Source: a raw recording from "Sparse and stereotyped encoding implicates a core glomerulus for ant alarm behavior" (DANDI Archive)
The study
The authors image odour-evoked calcium responses in the antennal lobe, the brain's first smell centre, of living clonal raider ants (Ooceraea biroi). They ask how alarm pheromones are represented across its glomeruli and how alike this is between individuals.

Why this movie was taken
It is one of many recordings in which ants received an alarm pheromone, a general odorant or paraffin oil (negative control). Here a worker, 92-99 days into adulthood, receives the alarm pheromone 4-methyl-3-heptanol (48%) from 2.3 to 7.3 s. GCaMP6s is in olfactory sensory neuron axons; a glomerulus brightens as calcium rises. Right antennal lobe; up is lateral, right anterior, though the picture may be rotated or mirrored. Two-photon, 40 volumes, about 1.2 s apart, 0-47.18 s; 0.385 µm per pixel. Each frame is a maximum projection of 8 of 33 planes (35-140 µm deep), so depth is lost. Left: fluorescence, dim planes brightened. Right: largest dF/F among the planes against the first two volumes, black 0% or less, white +150%; falls are not shown. Sideways movement was corrected per plane; depth drift and bleaching were not. Movement or drift can cause speckle, patches or bright edges at right. The recording was not selected for its content and may be uneventful.

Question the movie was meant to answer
Does fluorescence change in the antennal lobe around the odour pulse and, if so, where, when and for how long?

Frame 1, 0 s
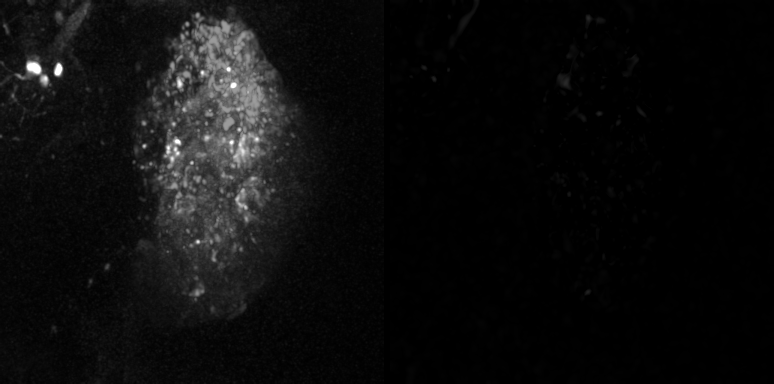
The right antennal lobe of this ant is at rest, before any odour arrives. Olfactory sensory neurons in the antenna send their axons here, and in insects generally, axons of neurons sharing a receptor converge on one glomerulus, where they synapse with projection neurons and local interneurons. Clonal raider ants have roughly 500 glomeruli, so an odour can be represented by which of these small units become active. GCaMP6s sits in the sensory axons, so a brighter glomerulus would report calcium entering its terminals as spikes arrive, which is the input to the lobe rather than its output.

The axon terminals already fluoresce at rest, outlining an elongated lobe packed with small, unevenly bright glomeruli; resting brightness reflects sensor level, depth and baseline calcium together. A few very bright bodies with fine processes lie outside the lobe and are probably other labelled cells.

The dF/F map is nearly empty, partly by construction, since this volume is half of its own baseline. The faint spots could be spontaneous activity, noise or slight movement. From 2.3 s, 4-methyl-3-heptanol will test whether the alarm pheromone recruits a few glomeruli or many, and how long their calcium stays raised.

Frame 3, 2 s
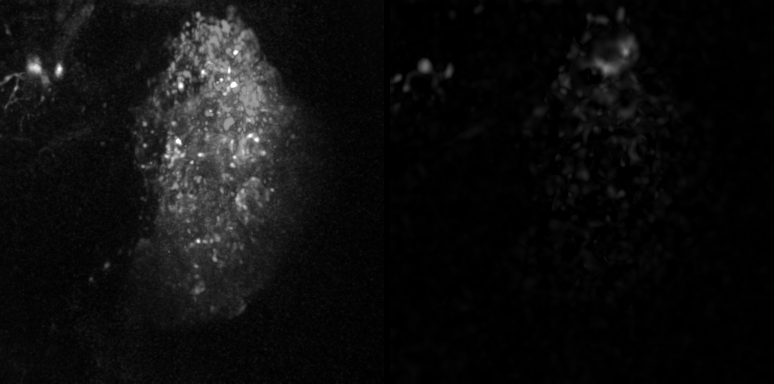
The lobe's first clear change is more likely tissue movement than odour input. It arrives in the volume that begins about 0.1 s after the valve opens, when a patch at the lobe's nominally lateral end rises as a hazy arc around a darker centre, where the previous volume showed only faint haze just below it. Sensory axons ending there could be admitting calcium, but odour must first travel to the antenna. In other recordings of this set, compact responses first show about 5 s after the valve command, and a study using the same approach takes its first five volumes as baseline, before responses are usually detected [PMC11265976].

The brain is shifting, probably in depth, and the shift starts before the odour command. The bright cells outside the lobe, which should not be odour-driven sensory terminals, already dim at 1 s, then blur further in the raw signal yet gain bright dF/F edges, while weak speckle appears across the lobe. The speckle is therefore best not read as widespread activation. The arc is stronger than the speckle, so unusually early input cannot be excluded.

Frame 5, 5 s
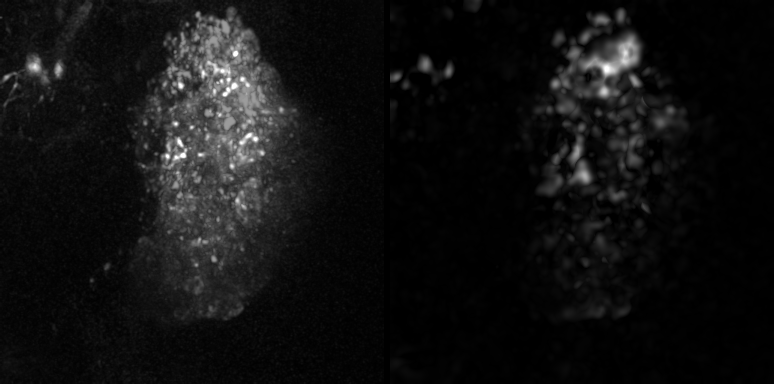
The lateral arc strengthens while the valve delivers 4-methyl-3-heptanol, but tissue displacement probably accounts for much of this. The arc keeps its place and brightens over successive volumes, modestly at first and then sharply, and a compact spot appears just medial to it. Sustained spiking, integrated by the slow GCaMP6s sensor, could build up this way. However, the raw pattern of small bright bodies at the lateral end is being rearranged as the arc grows, with new bodies appearing and others fading, as expected if a different depth is being sampled. Other recordings of this set show no compact odour responses yet at this time.

Mid-lobe, two patches on the nominally posterior side strengthen in step with the arc. The raw pattern of bright glomeruli there has also changed, a crescent on the opposite side strengthens, and the medial rim gains a bright edge, all suggesting that much of the lobe has shifted. The labelled cells outside the lobe show little further dF/F change, so they may miss movement within the lobe. The finer speckle still cannot be counted as broad activation.

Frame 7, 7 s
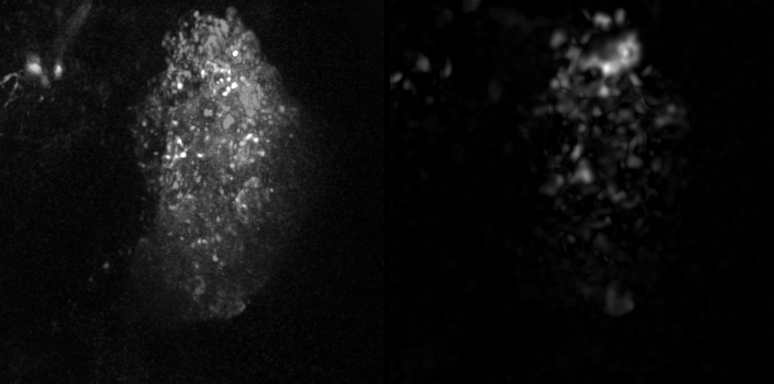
Sensory axon terminals at the medial tip of the lobe probably begin to admit calcium at 7 s, about 5 s after the valve opened. The thin rim there fades by 6 s, then a rounded patch appears, and in the raw signal a faint granular body fills in behind the lobe's edge. One dim volume beside an edge that has already moved would be weak evidence alone. However, other recordings from this same ant, given 4-methyl-3-heptanol or the related 4-methyl-3-hexanol, begin to brighten at this site in the same volume, so a glomerulus receiving odour input is now the better reading. The delay probably reflects odour travelling to the antenna.

The lateral arc and the spot just medial to it stay in place and dim modestly. The two mid-lobe posterior patches weaken by 6 s, with the valve still open. Receptor adaptation or presynaptic inhibition could do this, but these sites changed together from 2 s, before odour input would be expected, so tissue position is the likelier cause. The labelled cells outside the lobe lose dF/F by 7 s without regaining their original raw brightness, so the tissue has not simply returned.

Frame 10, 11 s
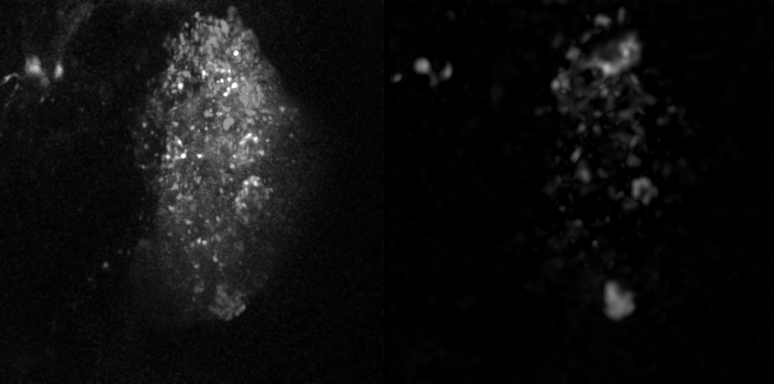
Two glomeruli probably respond to 4-methyl-3-heptanol now, just after the valve closes. The medial-tip patch jumps by 8 s and holds a compact, lobed outline about 14 by 11 µm through 11 s, as a granular cluster of terminals brightens there in the raw signal. On the nominally anterior side of mid-lobe, a ring about 10 µm across emerges at 10 s and is complete by 11 s, outlining a granular body already visible at rest. Both sites brighten at matching places and similar times in other recordings from this ant, and comparable medial and mid-lobe sites respond in another ant. That recurrence is hard to explain by chance displacement. Input to only a few glomeruli fits the sparse alarm-pheromone responses known in this species [PMC11265976].

The ring lags the tip by one or two volumes, perhaps because its receptors are less sensitive or slower.

The lateral arc is dimmer by 11 s, though unsteadily, and the posterior mid-lobe patches persist until 10 s, then weaken. The labelled cells outside the lobe regain dF/F, so the tissue is still moving, and part of the tip's early flare, including a brief tail along the edge at 8 s, probably comes from that.

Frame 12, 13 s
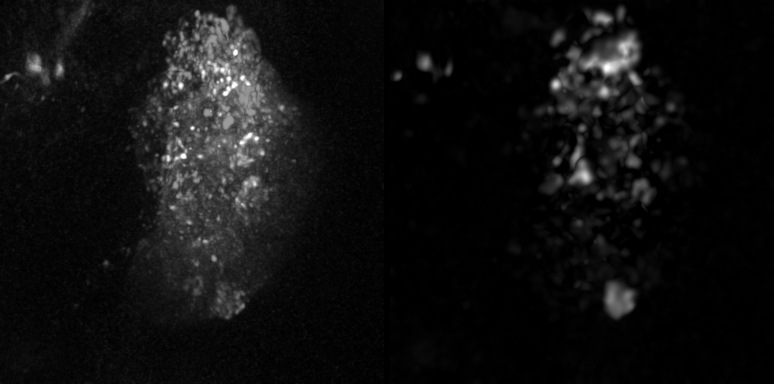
The two probable odour-responding glomeruli hold raised calcium about 5 s after the valve closed. The medial-tip patch keeps its lobed outline and nearly its full level at 12 to 13 s, and the anterior ring dims only slightly and loosens. Residual odour, continued firing of the sensory neurons, slow calcium clearance and GCaMP6s decay could all sustain them.

The rest of the lobe behaves differently. The lateral arc brightens at 12 s and again at 13 s, and the posterior mid-lobe patches recover in step, the nearer one becoming a bright wedge, while weak speckle thickens across the lobe. Residual odour or spontaneous firing could raise calcium in many terminals, but so synchronous a rise without a new stimulus more probably comes from tissue moving in depth. The labelled cells outside the lobe lose dF/F over the same volumes, which fits another shift of the sampled depth.

The tip and ring do not rise with the arc, so no single lobe-wide calcium change explains everything.

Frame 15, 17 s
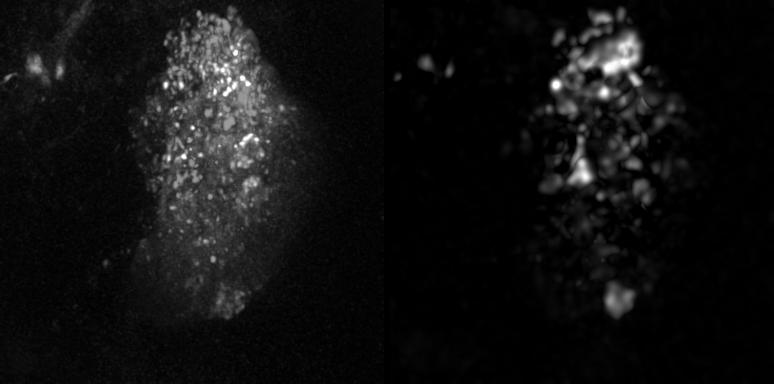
The odour-responding glomeruli stay active while the tissue around them rocks in depth. The anterior ring remains close to its highest level about 10 s after the valve closed. The medial-tip patch also stays well raised, though it swings by about a third between volumes, brightest at 16 s and weaker at 15 and 17 s. Calcium in terminals would not be expected to swing both ways this fast, so the swings are probably movement added to a lasting rise.

At 15 s the lateral arc, the posterior mid-lobe wedge and the speckle dim together while the ring firms up slightly. By 16 to 17 s the arc, wedge and speckle return, the arc now brighter than at 13 s or during the pulse, and the ring loosens. This opposition was also seen between 11 and 13 s. Reciprocal inhibition acting on sensory terminals is possible, but shared movement is simpler. A new peak in the arc so long after 4-methyl-3-heptanol stopped does not look like calcium clearance and further weakens its case as an odour response. The labelled cells outside the lobe end dimmer than at 13 s, so they do not share the lobe's rise.

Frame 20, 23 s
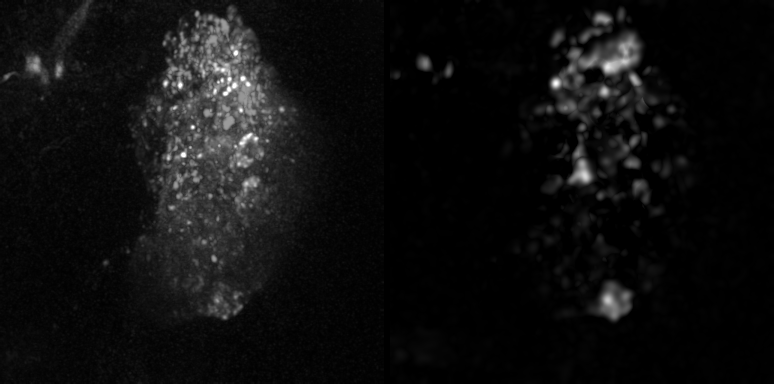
The anterior ring is now fading, as expected if calcium is clearing from an odour-responding glomerulus. It weakens gradually from 18 s and is down to roughly half its peak by 22 to 23 s, about 15 s after the valve closed. So slow a decline is longer than GCaMP6s decay alone would normally give, so lingering odour or continued firing probably contributes. The medial-tip glomerulus remains strongly raised, gaining a brighter core by 21 to 22 s and partly keeping it at 23 s. Renewed calcium entry is possible, but it flickers between volumes and a faint tail appears along the lobe's edge, so local movement contributes.

The rest of the lobe mostly holds its state from 17 to 22 s, so the rocking did not continue as a regular rhythm. The lateral arc, the posterior mid-lobe wedge and the small spots around them stay fixed, with only slight fluctuations, then dim together at 23 s without the ring clearly firming up. Tissue resting at a depth different from baseline would give this steady pattern, and is likelier than sustained firing at all these sites. The shared dimming could be another small shift.

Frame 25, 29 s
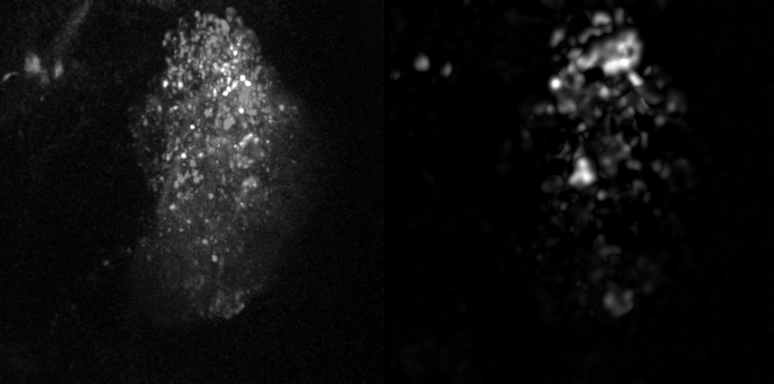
Calcium is probably falling in both odour-responding glomeruli. The medial-tip patch loses its bright core by 24 s and much of its signal by 29 s, about 22 s after 4-methyl-3-heptanol stopped, while its granular cluster dims in the raw image. The anterior ring is nearly gone by 29 s. Both approach baseline although the lateral arc is as bright as before, so the decline is not a shared loss of signal. It is uneven, however: the tip partly recovers at 25 and 28 s and the ring is clearest at 25 s, when the arc is weaker, so tissue moving in depth still modulates both.

Movement remains the best explanation for the arc and the posterior mid-lobe wedge. Both are dimmest at 25 s, brighten at 27 s as the ring fades, ease slightly at 28 s and strengthen again by 29 s. A fresh calcium rise in sensory axons this late would need lingering odour or spontaneous firing. Moreover, the labelled cells outside the lobe now dip at 25 s and recover with the arc, unlike at 17 s, which favours a shared shift.

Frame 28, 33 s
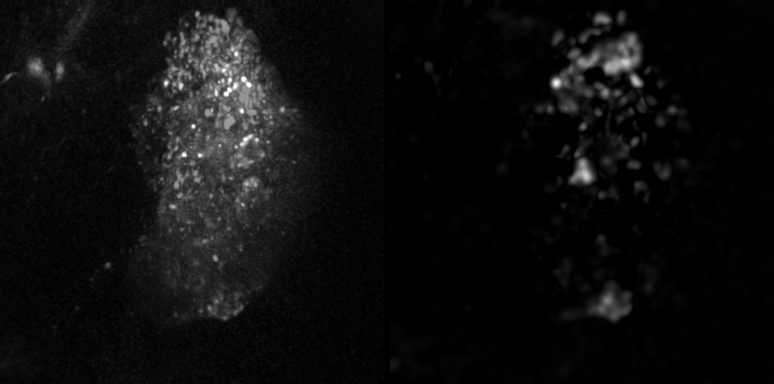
The lobe's steady state breaks within one volume at 33 s, and a shift of the tissue in depth explains this better than calcium clearing from sensory terminals. From 29 to 31 s the lateral arc, the posterior mid-lobe wedge and the small spots around them stay almost unchanged, more than 20 s after 4-methyl-3-heptanol stopped. All then dim together, while the labelled cells outside the lobe lose nearly all their dF/F and come into a different focus, with a fine process beside them clearer in the raw signal. Those cells should not follow odour input, so their shared change points to movement.

The medial-tip patch goes the other way, brightening and extending a tail along the lobe's edge. This too is probably displacement, and even so the patch stays well below its level just after the pulse, as expected if its calcium has largely cleared. The anterior ring stays faint and does not firm up as it did at 25 s, which also fits a response that has nearly ended. The arc and wedge remain above baseline in place, but any lasting calcium there cannot be separated from displacement.

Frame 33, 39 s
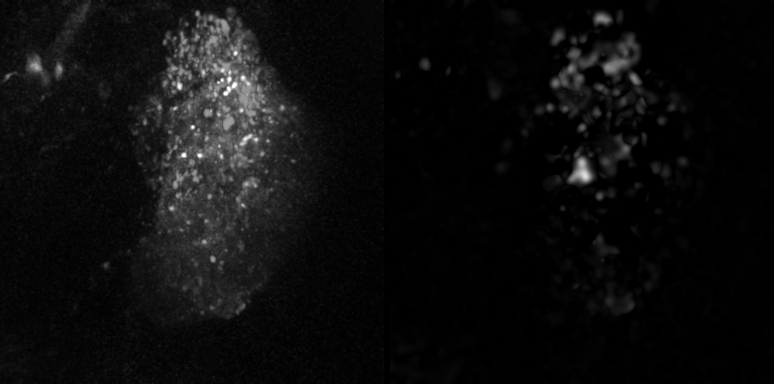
The odour response has largely ended in both probable responding glomeruli by 36 to 39 s, about 30 s after 4-methyl-3-heptanol stopped. The anterior ring is close to baseline. The medial-tip patch and its tail hold steady to 35 s, then shrink together within one volume, and the granular cluster thins in the raw signal. That abrupt step is more likely movement, since a tail along the lobe's edge should come and go with position, but it falls on a decline already under way for more than 10 s, which calcium clearance can explain.

The lateral arc and posterior mid-lobe wedge brighten at 34 s, ease, brighten again at 36 s and dim at 38 s. By 39 s the wedge recovers while the arc, and a compact spot at its posterior side, continue to fade. The arc and wedge therefore do not always share one state; separate calcium changes or uneven displacement could split them. The labelled cells outside the lobe also flicker, but not consistently with the arc, so they are an imperfect guide to movement within the lobe.

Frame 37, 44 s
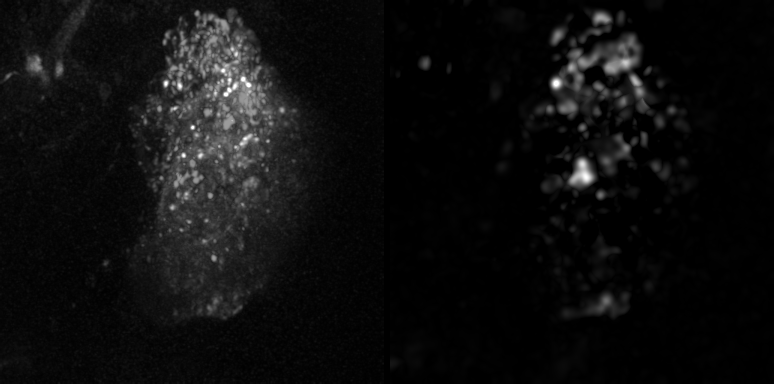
Sensory terminals in the lateral half and mid-lobe regain signal more than 30 s after 4-methyl-3-heptanol stopped, and tissue shifting in depth explains this better than renewed odour input. The compact spot on the posterior side of the lateral arc, which had been fading, brightens from 40 s and is strongest by 44 s. The arc, the posterior mid-lobe wedge and a string of spots on the anterior side strengthen more modestly, mostly by 41 s, and then hold. The anterior ring stays at baseline and the medial-tip patch stays weak, so the two glomeruli that probably answered the odour are not being driven again.

The compact spot matches one small bright body in the raw signal, so spontaneous calcium entry into a single glomerulus is possible. However, the tip's tail returns at 41 s, weakens and is back by 44 s, which favours displacement there. The labelled cells outside the lobe barely change, so any shift is probably uneven.

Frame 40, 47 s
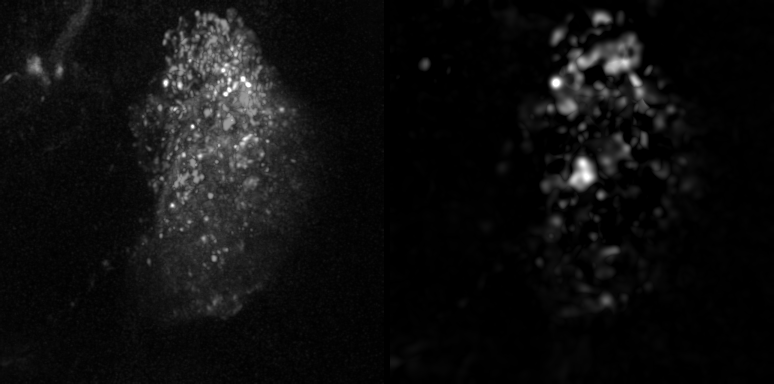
The recording ends with the two probable odour-responding glomeruli back near baseline, about 40 s after 4-methyl-3-heptanol stopped. The anterior ring no longer rises above rest. The medial-tip patch and its tail nearly vanish by 45 s, then return faintly by 47 s as new weak spots spread through the medial half and the raw pattern there changes, so the faint return is probably movement. Bleaching may have helped these signals fall, but nearby sites that stay bright show that it is not the main cause.

The lateral arc, its compact posterior spot and the posterior mid-lobe wedge stay in place above baseline, and the wedge ends slightly broader and brighter. Lasting calcium could do this, but tissue resting at a depth different from baseline is the better explanation, because these sites changed before odour input was expected and never recovered. The labelled cells outside the lobe stay almost steady, so any shift is uneven.

Overall, the medial tip and the anterior ring are the best candidate odour responses: they start near the end of the pulse, last about 20 to 25 s and fade. The lateral build-up during the pulse is not secure.

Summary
Olfactory sensory neurons send their axons into the antennal lobe's glomeruli. When odour makes them spike, calcium enters their terminals and GCaMP6s brightens, so this movie reports input to the lobe.

At 0 s the terminals show only resting fluorescence. The brain then shifts, probably in depth, starting before the odour command. An arc at the lateral end rises from 2 s and builds through 5 s, as posterior mid-lobe patches strengthen and the raw pattern rearranges; this is probably mostly displacement.

The likely odour response comes later. A granular glomerulus at the medial tip starts to brighten at 7 s and is strong by 8 s, and a ring on the anterior side of mid-lobe follows at 10 to 11 s. Both stay raised for many seconds. The ring is at about half its peak by 22 to 23 s and nearly gone by 29 s; the tip weakens unevenly from 24 s and is low after 36 s. Meanwhile the arc and a mid-lobe wedge fluctuate together, dim abruptly at 33 s and remain above baseline at 47 s.

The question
Yes, fluorescence changes around the pulse, and two sites are probably odour-evoked: the medial tip and the anterior mid-lobe ring. They start about 5 to 8 s after the valve command, near or just after its end, and last roughly 20 to 25 s. The lag is probably largely odour delivery. Other recordings from this ant, given the same odour or 4-methyl-3-hexanol, brighten at both places with similar timing, and comparable sites respond in another ant.

The arc, wedge and speckle cannot be counted as responses. The arc appears within the volume that starts 0.1 s after the valve opens, exceeds its pulse level near 17 s and never recovers. Movement also makes the tip flicker, so its exact duration is uncertain. Without a paraffin oil trial, specificity is not settled.

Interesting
1. Only two compact sites give a convincing response among roughly 500 glomeruli, in line with the sparse alarm-pheromone responses reported in this species [PMC11265976]. Confidence is moderate, because only 8 of 33 planes are shown and movement could hide weak responses. Repeating the analysis on all planes, registered in three dimensions, would test it.

2. The tip leads the ring by one or two volumes. Its sensory neurons may have more sensitive or faster receptors, or movement may have exaggerated its first rise. Confidence is low. Faster imaging of these two glomeruli across a range of concentrations would separate these.

3. Both responses outlast the 5 s pulse by many seconds. Lingering odour, prolonged firing and slow calcium clearance could all contribute; in flies, sensory axons also show calcium responses after odour ends [PMC5960692]. Confidence is moderate that the signals are prolonged and low for the cause. Measuring odour clearance at the antenna and recording sensory spikes would test it.

